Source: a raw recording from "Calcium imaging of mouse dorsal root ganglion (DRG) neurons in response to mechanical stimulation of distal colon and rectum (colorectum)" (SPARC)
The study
The authors keep mouse colorectum, spinal nerves and T12 to S1 DRGs connected ex vivo in warm Krebs solution, stimulate the colorectum mechanically and then chemically, and image sensory neurons to characterise colorectal afferents and where they lie in the ganglia.

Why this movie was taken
It is one of many recordings, across mice, ganglia and stimuli, made to find neurons responding to colorectal stimulation. This is the S1 DRG of a 23-week male in the zymosan group (treatment not explained). VGLUT2-Cre x Ai95D neurons express GCaMP6f (brighter when calcium rises). The stimulus, inferred from the file name, is probably graded distension (15 to 60 mmHg); onset times are not recorded. Only a small share of the neurons serve the colon. Top panel: widefield fluorescence, reduced in size. Bottom: the same field, aligned, showing local rise over baseline relative to surroundings (black none, white 6%), lightly smoothed; it hides field-wide changes, and movement, focus shifts, debris or dust can light it up. 175 frames span about 0 to 35 s (timed from this mouse's other recordings); one frame in 12 was kept, so brief events may be missed. Scale unknown.

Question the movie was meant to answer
Do any neurons in this ganglion change fluorescence during the recording, and if so which, when and for how long?

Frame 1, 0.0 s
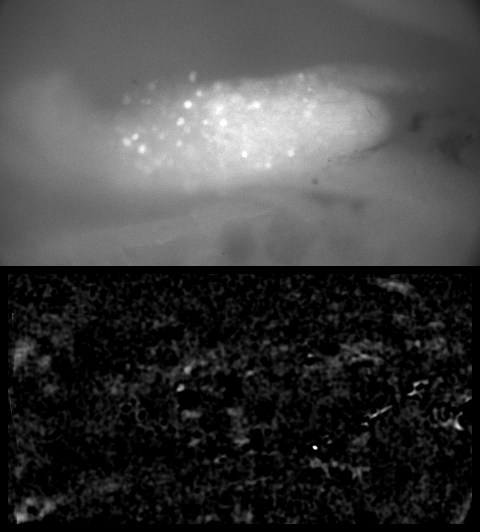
The S1 dorsal root ganglion holds the cell bodies of sensory neurons, each with a single axon that splits, one branch running to the periphery and one to the spinal cord. From other work, sacral afferents reach the colorectum through the pelvic nerve. Stretch of the gut wall opens mechanosensitive channels in their endings, and the spikes travel up the axon and can invade the soma. Voltage-gated calcium channels then open there, so GCaMP6f brightens for as long as firing keeps calcium up. The experiment, probably graded distension, asks which few of these VGLUT2-lineage neurons serve the colon, and whether they respond briefly or throughout the stretch. Zymosan inflames the gut in other studies and can sensitise such afferents, but its use here is unexplained.

For now the ganglion looks at rest, with no convincing neuronal response. Scattered somata stand out above a diffuse glow from out-of-focus cells and fibres; their steady brightness may reflect strong indicator expression or high resting calcium, not firing. Two bright somata show weak, partial rises, but rims around neighbouring cells suggest a slight shift instead. The strongest signal sits on a dark speck outside the ganglion, and the streaks follow dark tissue edges, so neither reports calcium.

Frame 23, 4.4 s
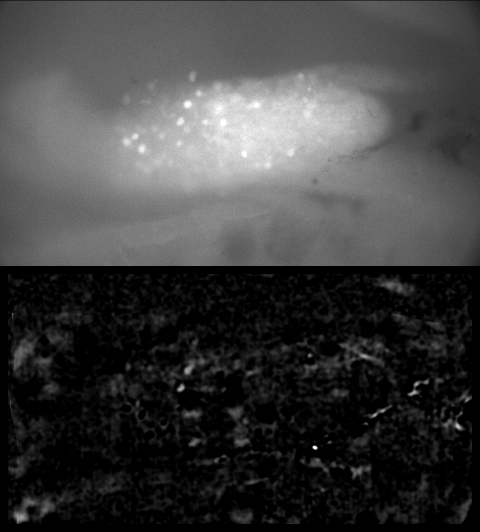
The S1 neurons stay quiet over these 4.4 s: no soma shows a clear calcium rise that starts, peaks or decays. The two bright somata with weak partial signals keep them almost unchanged from frame to frame. In other neurons, a short burst lifts GCaMP6f within a fraction of a second and the signal then fades over about a second or a few. A signal already present at the start that stays level is therefore a poor fit to a brief burst. It favours the small positional offset suggested earlier, though steady firing that began before the recording cannot be ruled out. The thin rims around neighbouring somata persist too, as do the speck and dark tissue edges outside the ganglion.

This silence does not show that the ganglion lacks colonic afferents. Distension may not have begun, or may still be below their threshold, and the few colonic somata may lie out of focus.

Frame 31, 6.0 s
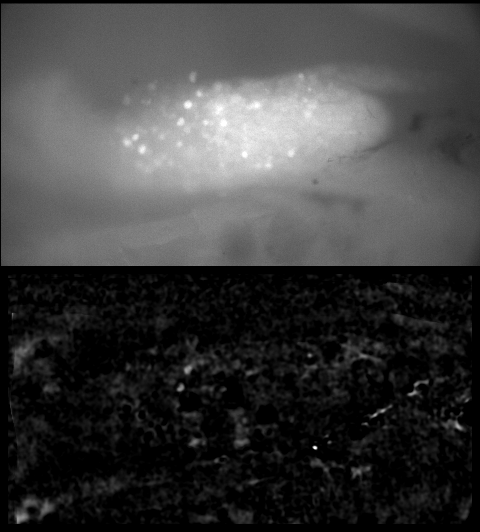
The S1 neurons still show no calcium response, but the whole preparation appears to move slightly near 6.0 s. The aligned field gains a blank margin on two sides while the somata keep their pattern and brightness, so the tissue was displaced as a unit. Distension tugging through the attached nerves could do this, as could gut contraction, bath flow or handling. Movement alone cannot mark stimulus onset, and it is no sign of firing.

The shift also tests the earlier readings. The thin rims around the neighbouring somata weaken as the alignment changes, which supports their being positional. The weak signals on the two bright somata persist, however, so a simple sideways offset explains them less well than I suggested. A slight focus difference or modestly raised, steady calcium remains possible. With neither an onset nor a decay, they cannot yet be called colonic responders.

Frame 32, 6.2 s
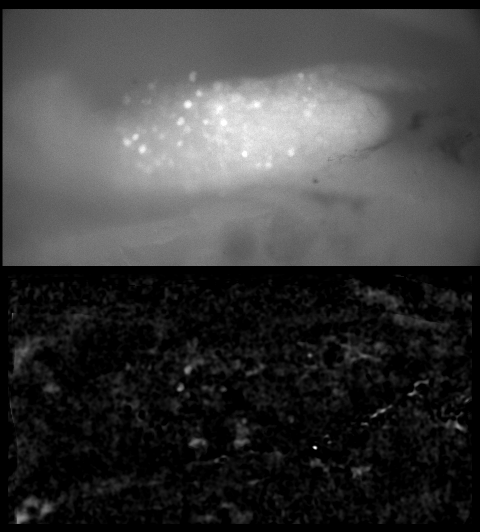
The S1 ganglion is still being carried along as one piece, and one neuron near its upper margin may be just starting to fire. The blank margin left by alignment roughly triples along one edge within 0.2 s, while the somata keep their arrangement and brightness. So the displacement noted at 6.0 s is continuing rather than being a single jolt. A pull through the attached nerves, perhaps as the colorectum is distended or contracts, would fit, but so would bath flow or handling.

GCaMP6f is fast enough for a strong burst to start showing within 0.2 s. A spot beside a steadily bright soma brightens by about 2% as the tissue moves, too little yet to separate from a shift of that soma's edge. The two bright somata keep their weak signals through this further movement, which again argues against a simple sideways offset but gives no sign of new firing. A bright soma near the lower margin gains a very faint signal, too small to separate from movement or flicker. The broad patch that appears beyond the ganglion's upper margin has no cell-like shape, so it probably reflects shifting tissue or focus.

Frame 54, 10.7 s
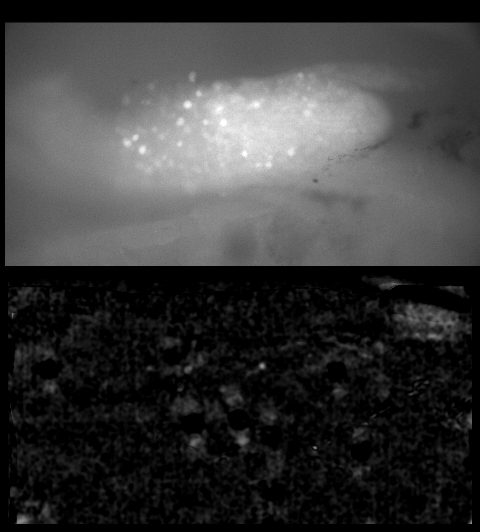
One S1 neuron now gives the first convincing response: it has probably fired a burst, letting calcium into its soma and then clearing it. A compact, soma-sized GCaMP6f signal beside a steadily bright soma near the ganglion's upper margin starts to rise at 6.2 s, within about 0.2 s of the first movement. It peaks about 10% above baseline at 8 to 8.5 s, holds until about 9.3 s and has fallen to roughly a third by 10.7 s, so it has lasted over 4 s. In other mouse DRGs one spike lifts GCaMP6f by a few per cent and the signal clears in 1 to 2 s (PMC6513768), so this was probably a train of spikes.

The ganglion shifts further by 7.0 s and then largely stays displaced while this signal fades, so movement alone explains it poorly. If the displacement marks a held distension, the neuron may be a colonic afferent that fires mainly early in the stretch and then adapts. Spontaneous firing or a tug on its axon remains possible.

The weak signals on the two bright somata fade without a clear transient, so focus or position now seems likelier than the steady firing I left open. Paired dark and light blotches probably reflect fixed optical dust realigned against moved tissue, not other neurons responding.

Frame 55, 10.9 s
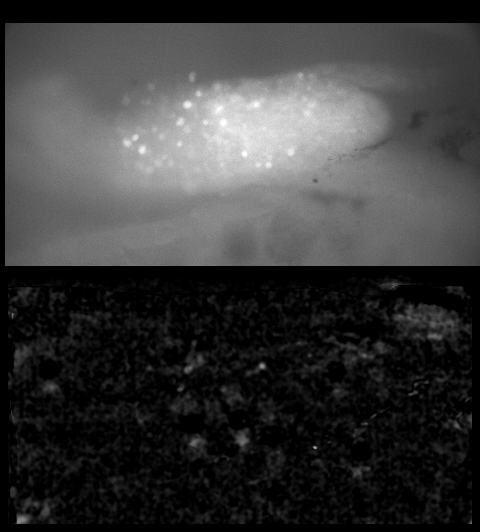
The neuron that responded near the upper margin is probably still clearing calcium from its soma. Its compact GCaMP6f signal stays about as strong from 10.7 to 10.9 s, with no second rise to suggest another burst. Pumps and mitochondrial uptake typically take seconds to restore resting calcium after a strong burst, so 0.2 s should change little. More than 4.5 s after it began, the signal has not yet gone. Part of this remnant could be positional: it sits at the edge of a steadily bright soma, and a faint streak now lies along that soma's lower side.

No other neuron joins in. The thin, partial signals beside other bright somata follow their edges rather than filling cell bodies. Meanwhile, several blotches and the patch beyond the ganglion weaken together, which fits a small shift or focus change, not calcium decay in many cells.

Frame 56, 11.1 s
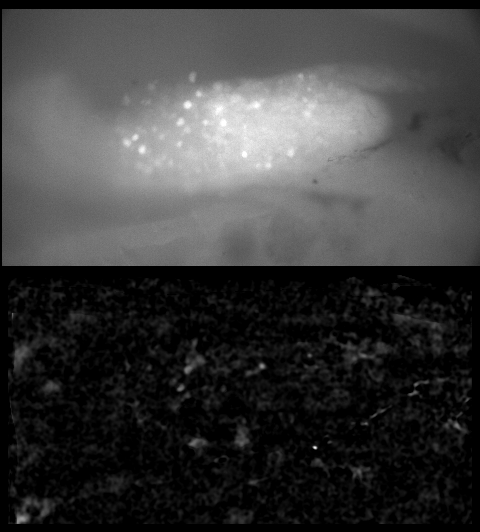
The S1 ganglion is now moving back toward its earlier position, and its neurons add no new calcium response. Within 0.2 s the blank alignment margin shrinks by more than half, so whatever displaced the tissue from about 6.0 s is letting go. If distension pulled on the nerves, this could be its release, though a gut contraction ending, bath flow or handling would also fit. No soma brightens sharply, so there is no sign of an "off" response yet.

The neuron near the upper margin keeps a slightly weaker GCaMP6f signal through this recoil. A purely displacement-driven signal should have changed more, so slow calcium clearance remains likely, although the streak along the neighbouring soma persists and some edge effect may be mixed in.

The round dark blotches and the patch beyond the ganglion largely vanish with the recoil, supporting dust and position rather than calcium. The small signals that strengthen slightly at the two bright somata probably have the same cause.

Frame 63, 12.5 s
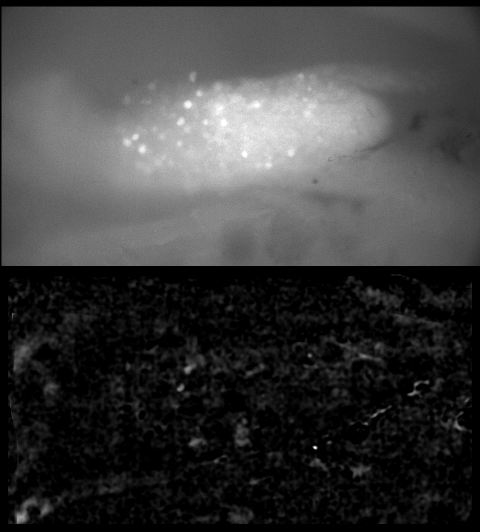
The responding S1 neuron near the upper margin now seems to finish clearing the calcium from its burst. Its compact GCaMP6f signal fades stepwise from 11.1 s, is barely separable by about 11.7 s and does not return by 12.5 s. That puts the whole event at roughly 6 s from its start at 6.2 s, with no second burst. Pumps and mitochondrial uptake would give such a gradual fall once firing slows or stops. A weak streak along the neighbouring soma outlasts the spot, so that part is probably an edge effect.

The tissue's return has slowed, leaving only a small residual displacement. No neuron fires as it settles, so there is still no "off" response. The two bright somata keep weak, level signals that strengthened with the return, favouring position or focus, although modestly raised calcium is possible. Dark blotches reappear and a linear streak sharpens near the ganglion's tip; neither resembles a responding soma.

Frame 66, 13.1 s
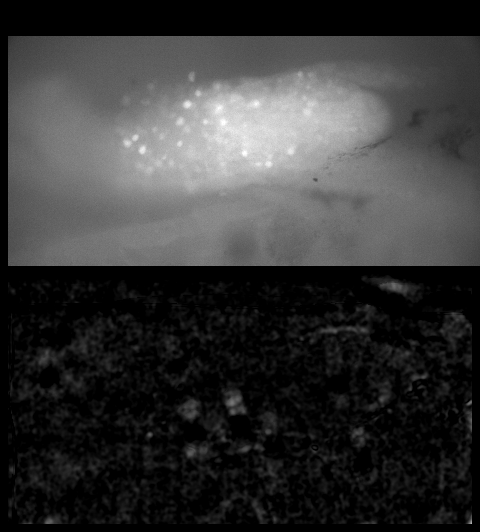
The S1 ganglion is being displaced a second time, again as one piece, and its neurons have not yet answered with a clear calcium rise. The alignment margin starts to widen by 12.7 s and grows quickly through 13.1 s, while the somata keep their arrangement. A repeated pull could come from a second distension step or a gut contraction, though bath flow or handling would also fit.

As the tissue moves, the weak signals on the two bright somata vanish along with those on the speck and dark tissue edges. Calcium in neurons would not be expected to track inert debris, so position or focus is now the better explanation for those somata. The streak beside the earlier responder also disappears, supporting an edge effect. A bright soma near the lower margin regains a faint signal like the one at 6.2 s, again during movement, so it is probably positional. The paired light and dark blotches fit realigned dust.

The earlier responder remains silent. If it fires again after this displacement, a shared stimulus becomes more likely.

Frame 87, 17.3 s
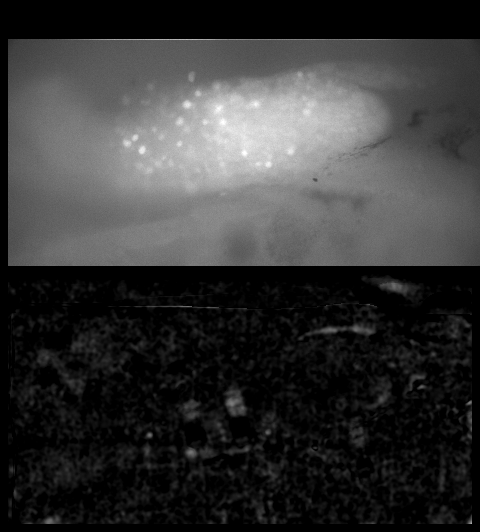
The S1 ganglion is now held in its second displacement, nearly twice as far as in the first, and the earlier responder does not fire with it. The tissue completes most of its shift by about 13.3 s and then stays put, with only slight drift, through 17.3 s. A larger pull would fit a stronger distension step. The first response lasted about 6 s, so a similar one should have been visible, yet no compact signal returns beside its bright neighbour. This weakens the link I proposed between displacement and firing. The burst may have been spontaneous, though adaptation after the first response could also explain the silence.

A small, roughly soma-sized signal at the ganglion's lower margin sharpens as the shift completes, then stays level. Steady firing by a slowly adapting afferent could look like this, but it lies among paired dust blotches, and fainter spots on nearby somata strengthen with the same shift, so position is likelier. If calcium is responsible, it should outlast the tissue's return and decay gradually. The long streak follows the ganglion's edge, not a neuron.

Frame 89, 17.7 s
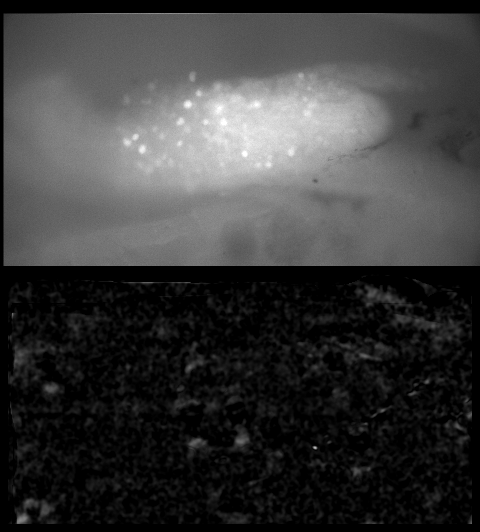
The S1 ganglion is released from its second displacement, and no neuron marks the release with an "off" response. The tissue holds for about 4 s, then recoils from 17.3 s, faster in the second half of this interval. Both displacements began about 7 s apart and lasted a similar time. That regularity makes a one-off knock less likely and fits repeated distension or rhythmic gut contraction, though pulsed bath flow could also do it.

The recoil also settles the test I set. The compact signal on the lower-margin soma, and fainter spots on nearby somata, disappear or blur into shifting blotches within 0.4 s. Calcium left by sustained firing should have taken longer to clear, so position and focus explain them better than a slowly adapting afferent. Lower-edge somata and the debris speck look softer now, suggesting the tissue also moved in depth. The earlier responder stays silent: its single burst began with the first pull but has not been repeated with the second.

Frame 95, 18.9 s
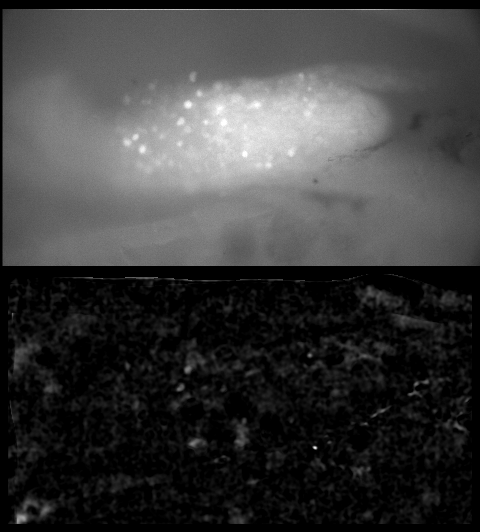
The S1 ganglion completes its second return to near its starting position, and no neuron shows a clear calcium transient as it settles. The alignment margin shrinks quickly until about 17.9 s, then closes slowly, as expected if attached nerves and connective tissue relax elastically once a pull ends. Gut contraction, distension release or bath flow remain possible causes.

The two bright somata regain their weak signals by about 17.9 s and hold them, as they did after the first return, while the outside speck and tissue streaks are also lit. Signals that vanish with displacement and return with position, alongside inert debris, are very unlikely to report firing.

One small soma near the upper margin, toward the ganglion's tip, gains a faint, tiny spot that strengthens slightly through 18.9 s. Weak calcium entry is possible, but the rise accompanies the tissue's settling, so position is likelier. If it fades over seconds while the tissue stays still, calcium would become more plausible.

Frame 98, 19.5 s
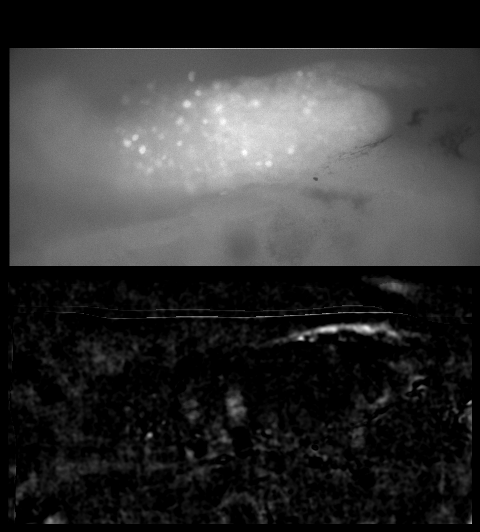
The S1 ganglion is being pulled a third time, and no neuron shows a separable calcium response yet. It barely moves by 19.1 s, then shifts quickly to 19.3 s and further by 19.5 s, already about 2.4 times as far as in the first pull and beyond the second. Starts near 6.0, 12.7 and 19.1 s make a roughly 6.5 s rhythm. Regular pulls that grow each time fit rising distension steps, like the 5 s steps of 15 to 60 mmHg used in an earlier study of this preparation (PMC6513768), better than rhythmic contraction or bath flow, though neither is excluded.

The tiny spot near the tip weakens as movement begins and is lost by 19.3 s, so its fading cannot serve as the still-tissue test I proposed; position is likelier. The two bright somata lose their compact signals again. The outside speck sharpens as its signal vanishes, pointing to a change in depth.

The strong new band follows the ganglion's upper edge across many cells, so it probably reflects tissue tilting or deforming. Small knots along it overlie marginal somata, where a real response could be masked. A faint spot on a lower-margin soma resembles the one in the second displacement, favouring position again.

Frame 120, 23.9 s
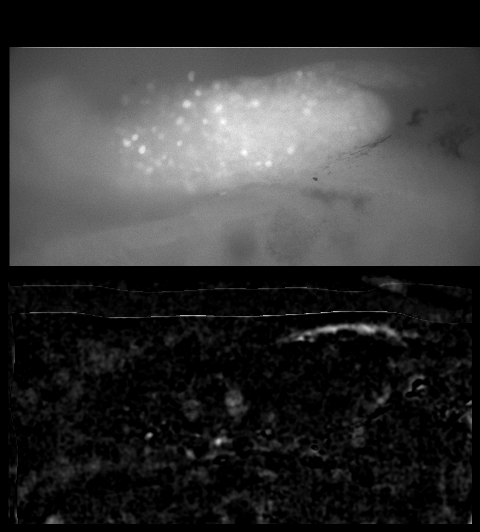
A second S1 neuron has probably started firing and taken in calcium, this time while the tissue is held displaced. A compact, roughly soma-sized GCaMP6f signal grows out of faint mottling in the lower part of the ganglion. It is a diffuse patch by 22.5 s, tightens and brightens by 23.1 s and persists at 23.9 s. No bright soma marks the spot, so the cell may be dim at rest or slightly deep.

From 20.3 to 23.1 s the tissue barely moves, and the upper-edge band and lower-margin spot stay level, so displacement explains this local rise poorly. It lies beside a dust blotch, however, which leaves some doubt. The rise comes about 3 s after the shift began. Gut pressure slowly reaching a high-threshold afferent could cause such a delay, but so could spontaneous firing.

The earlier responder stays silent. By 23.9 s the tissue may be starting its return; a true calcium signal should outlast it and fade gradually.

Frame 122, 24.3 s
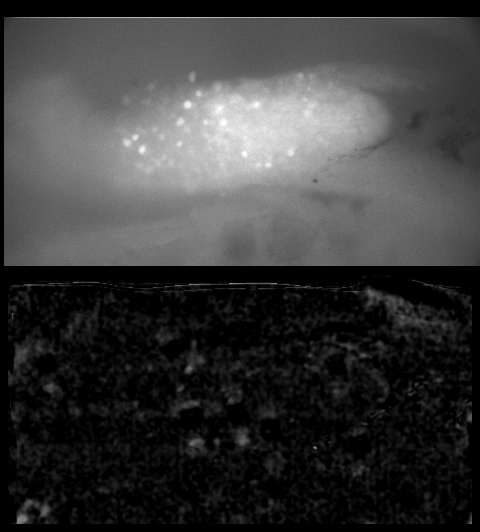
The S1 ganglion is released from its third displacement, and the second neuron loses its GCaMP6f signal with it, though it probably did fire. Its compact signal in the lower ganglion drops from about 4% at 23.9 s to about 2% at 24.1 s and under 1% at 24.3 s. The fading spot stays with the same patch of tissue while the ganglion recoils past the fixed dust, so dust explains it poorly. That patch was also dim earlier in the hold, at nearly the same displacement, so position alone does not light it.

The fall is faster than the first responder's. DRG somata can return to baseline within 1 to 2 s of a spike (PMC6513768), and a change in depth during the recoil probably dims the cell further. Firing that builds late in a hold and stops at release would suit a stretch-driven afferent, but one event could coincide by chance.

The recoil is fastest before 24.1 s and then slows, so attached nerves and connective tissue probably relax elastically after a pull. The upper-edge band disappears with it, confirming tissue tilt rather than firing across many cells. Broad new blotches in the lower ganglion and a weak streak at a bright upper-margin soma appear only with this return; neither is yet a convincing "off" response.

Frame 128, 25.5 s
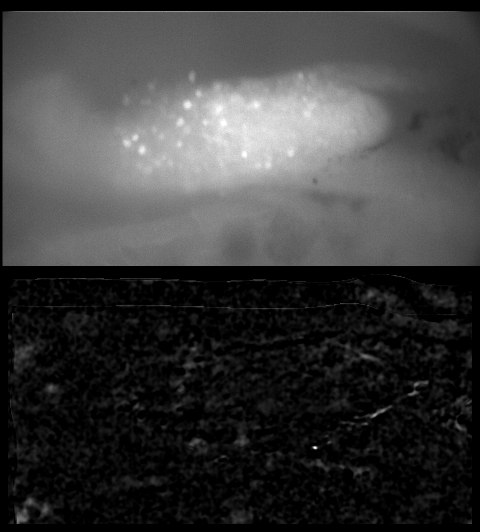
The S1 ganglion finishes its third return slowly, and no neuron shows an "off" response as the attached tissue relaxes. Alignment drifts only gradually through 25.3 s, while the outside speck and the dark tissue edge near the ganglion's tip light up steadily. These structures hold no neurons, so their rise reports settling position or focus.

The broad patches in the lower ganglion that appeared with the release stay nearly level until 25.3 s, then dim within 0.2 s along with much of the surrounding mottling. Calcium clearing from a soma should fade over seconds, so these patches are probably optical or positional too. A tiny spot near the upper margin, toward the tip, returns and is lost in the same way, as a similar one did around the second return, which again favours position.

The sudden change at 25.5 s, with a second margin line, may mark a fourth displacement. It falls where the roughly 6.5 s rhythm predicts, but one frame cannot confirm it. The early burst and the firing late in the third hold remain the only probable responses.

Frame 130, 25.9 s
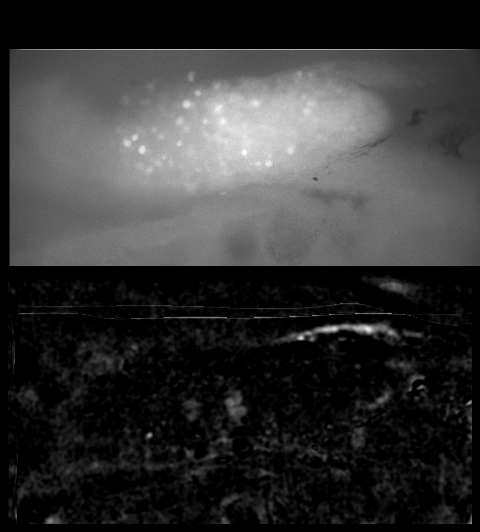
The S1 ganglion is now clearly in a fourth displacement, and none of its neurons has yet shown a calcium response that can be separated from the movement. The alignment margin grows steadily through 25.7 and 25.9 s, confirming the onset suspected at 25.5 s and extending the roughly 6.5 s rhythm. Repeated distension steps could pull this regularly, as could rhythmic contraction or pulsed flow. If successive steps rise in pressure, a colonic afferent that fired at the first should usually fire again, so the early responder's continued silence weakens that link, although adaptation remains possible.

The upper-edge band returns and the outside speck sharpens as its signal disappears, so the tissue is probably tilting and changing depth again. A compact spot on a small lower-margin soma strengthens with the shift, much as in earlier displacements, which favours position. The two-lobed patch in the mid-ganglion is larger and more diffuse than a soma and lies near dark blotches, so dust is likelier than firing.

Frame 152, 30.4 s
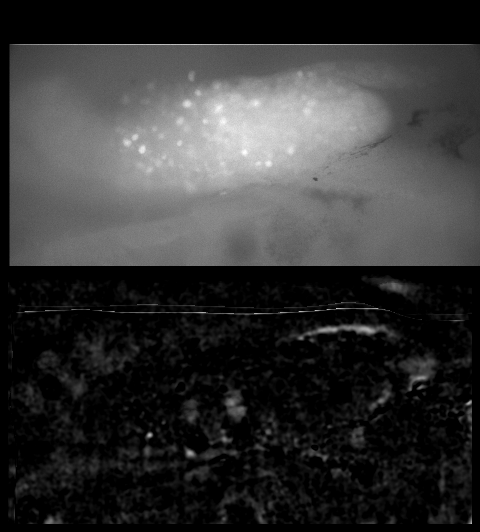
The S1 ganglion is held in its fourth displacement for about 5 s, and none of its neurons shows a convincing calcium response. The alignment margin peaks near 25.9 s, about as far as in the third pull, and then creeps back slowly, so nerves and connective tissue are probably yielding under a sustained pull while most of the shift remains. A second margin line at 30.4 s may mark the start of release, which would match the length of earlier holds.

The lower-ganglion neuron that fired late in the third hold stays dark here. The tissue reaches almost the same position, so position alone did not produce its earlier signal. A high-threshold colonic afferent should usually fire again if this step was as strong or stronger, so its link to the stimulus is weak too.

Two small spots on lower-margin somata, the second sharpening by 26.8 s, stay nearly level, as does the two-lobed mid-ganglion patch. A slowly adapting afferent could fire this steadily, but similar spots have appeared with earlier displacements, so position is likelier; real calcium should outlast the release. The upper-edge band thins as the tissue creeps back, supporting tilt.

The early responder has now stayed silent through three further displacements, so that burst was more probably spontaneous than driven by them, although adaptation remains possible.

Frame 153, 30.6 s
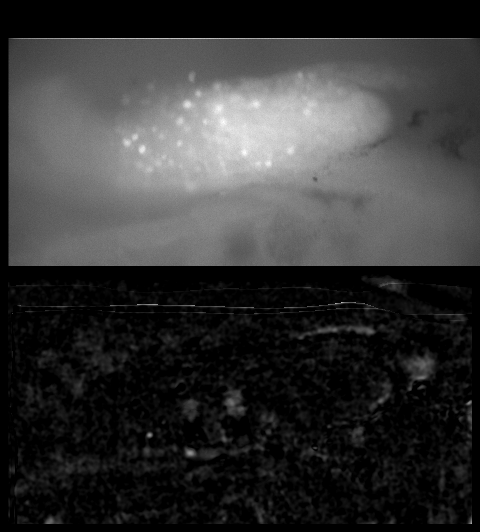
The S1 ganglion is starting its release from the fourth displacement, and no neuron answers with an "off" response so far. The alignment margin narrows modestly within 0.2 s, confirming the release suspected at 30.4 s, though most of the shift remains. The hold of roughly 5 s resembles the earlier ones, so the same repeated cause is probably acting, whether distension, gut contraction or pulsed flow.

The upper-edge band dims as the tissue begins to move back, again pointing to tilt rather than calcium in many marginal cells. The debris speck and fine tissue edges soften together, so the ganglion is probably also changing depth.

The two lower-margin somata keep their compact signals, only slightly weaker, and the two-lobed mid-ganglion patch also persists. Calcium could survive this long, but so could a positional signal while the return is incomplete. The next second should separate them: sustained firing should leave a gradual decay, whereas position should vanish with the recoil.

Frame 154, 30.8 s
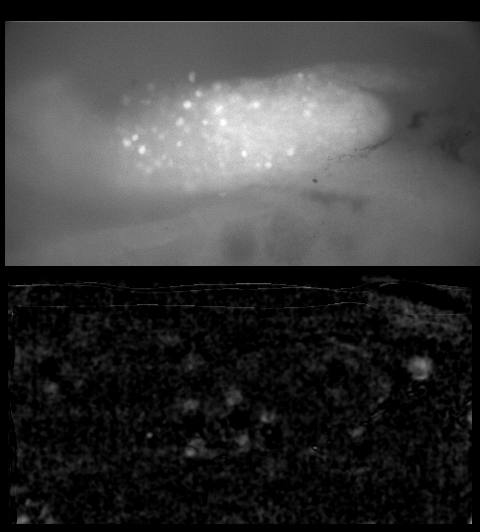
The S1 ganglion is now recoiling fast from its fourth displacement, and one lower-ganglion neuron may be starting to fire as it goes. The alignment margin shrinks far more than in the previous 0.2 s, so the release starts gently and then accelerates, as in the second release. Nerves and connective tissue probably spring back once the pull ends.

A small spot in the lower ganglion toward the tip, just above a pair of bright somata, brightens by about 3% within 0.2 s. It lies among soft patches beside dark blotches that resemble the third release and are probably realigned dust. At the same point of that release, however, this spot was dark, so a new calcium rise, an "off" response or a chance burst, is possible.

The test I set is leaning toward position for the two lower-margin somata. They lose much of their compact signal within 0.2 s, one fading to a faint point and the other breaking into an irregular patch, whereas the early responder took seconds to clear its calcium. Faint remnants remain while the return is incomplete, so a small calcium component is not excluded. The upper-edge band nearly vanishes too, again fitting tilt.

